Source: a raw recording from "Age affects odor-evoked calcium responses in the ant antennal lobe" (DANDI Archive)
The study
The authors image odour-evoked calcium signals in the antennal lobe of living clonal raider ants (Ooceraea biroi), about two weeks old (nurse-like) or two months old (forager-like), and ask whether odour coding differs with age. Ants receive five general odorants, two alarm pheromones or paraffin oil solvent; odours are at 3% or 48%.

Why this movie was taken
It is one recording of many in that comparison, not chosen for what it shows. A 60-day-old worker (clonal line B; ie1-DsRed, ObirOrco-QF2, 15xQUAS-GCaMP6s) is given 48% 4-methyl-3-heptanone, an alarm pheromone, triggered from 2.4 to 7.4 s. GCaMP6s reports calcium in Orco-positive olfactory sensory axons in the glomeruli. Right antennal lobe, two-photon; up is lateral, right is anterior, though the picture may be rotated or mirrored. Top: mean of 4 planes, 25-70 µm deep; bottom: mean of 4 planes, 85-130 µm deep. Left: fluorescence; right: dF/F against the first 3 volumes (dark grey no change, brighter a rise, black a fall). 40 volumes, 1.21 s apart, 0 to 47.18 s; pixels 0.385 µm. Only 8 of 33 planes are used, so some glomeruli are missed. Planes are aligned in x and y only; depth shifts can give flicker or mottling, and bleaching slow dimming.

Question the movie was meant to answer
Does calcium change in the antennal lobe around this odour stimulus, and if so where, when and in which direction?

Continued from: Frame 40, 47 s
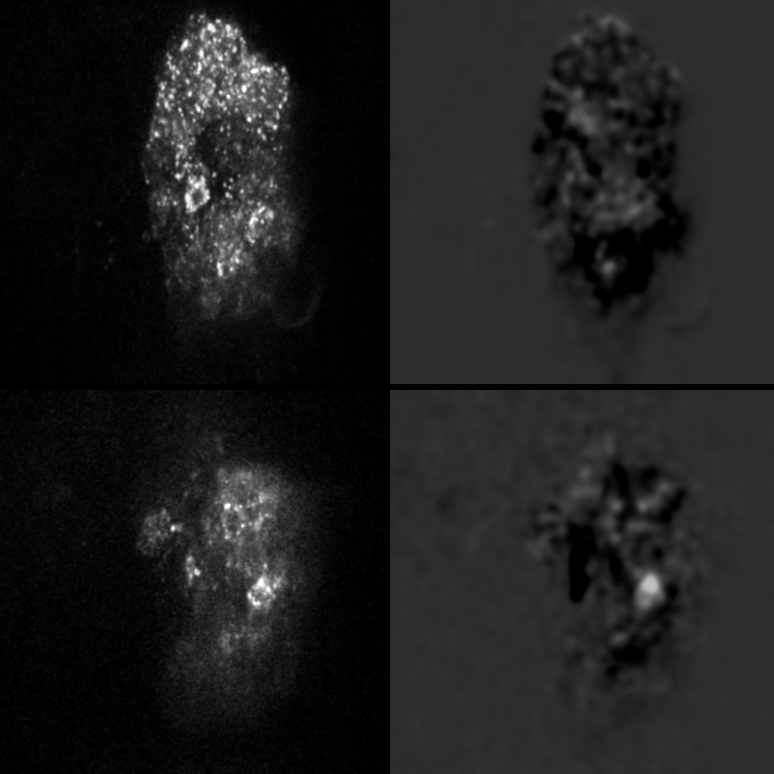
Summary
Olfactory sensory neurons send axons from the ant's antenna into antennal lobe glomeruli, each generally thought to collect one receptor type. When odour makes them fire, calcium enters their terminals, and GCaMP6s reports this input rather than the lobe's output. The axons are near rest at 0 s. After the trigger opens at 2.4 s, one deep glomerulus near the anterior edge rises by about 20% at 5 s, 50% at 6 s and 85% at 7 s, with a brighter ring in raw fluorescence. It goes on climbing after the trigger closes, to about 120% at 17 to 19 s, then declines slowly to about 95% at 38 s and 80% at 47 s, partly through bleaching. A more lateral deep glomerulus rises more weakly from about 7 s, reaches about 46% at 17 s, drops in one step as the tissue shifts, and fades to near baseline by 47 s. A patch anterior to them reaches about 20%, and a few superficial posterolateral terminals may respond weakly. Most other sampled axons show no convincing response. The diffuse deep medial rise at 5 to 8 s is gone by 10 s and also follows ethanol in this ant, so movement probably explains it, and movement with some bleaching probably explains the later superficial and deep falls.

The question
Largely yes. Calcium rises around the stimulus: the anterior deep glomerulus is flat at 0 s, strong at 7 s and still raised at 19, 31 and 47 s. A second rise, lateral to it, is probable from 8 to 31 s, but its late course is blurred by movement. Both are increases. The superficial medial fall and the dark strip along the posterior bundle do not establish inhibition, because the tissue moves. In a second trial of this ant with the same odour the same glomerulus rises to about 120%; with ethanol it reaches only about 20%, unevenly and amid displacement. Airflow alone is therefore an unlikely cause, although no solvent trial was compared. Two other ants given this pheromone show one clear deep anterior response, of about 65%, and one of about 20%. The movie cannot show full recovery or unsampled responses, and one trial says nothing about age.

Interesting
1. The response outlasts the trigger by almost 40 s and peaks about 10 s after it closes. Lingering odour, prolonged receptor activation or slow calcium clearance could keep axon terminals active, possibly prolonging alarm; clearance alone would not explain the late climb. The persistence is fairly certain, since it recurs in this ant's second trial, but its cause is unknown; another ant's weaker response is almost gone by 47 s. Test with photoionisation measurements of odour, lower doses, longer recordings and antennal electrophysiology.

2. The lateral glomerulus rises about 2 s after the first and builds more slowly. Its receptor may be less sensitive, so it could respond later as odour accumulates. Confidence is low, because movement affects this region and the second trial shows only a weak, broken rise there. Test with more trials, a dose series and faster imaging with full-depth motion correction.

3. Brain movement becomes obvious at about 4 s, soon after the trigger. A similar shift follows ethanol in the same ant at about 5 s, so it need not be a reaction to the alarm odour; valve airflow, a general response to odour or spontaneous movement would all fit. Confidence in an alarm-specific link is low. Test by filming antennae and legs during imaging, with solvent and blank-air controls, and by tracking an activity-independent fluorophore in the same axons.

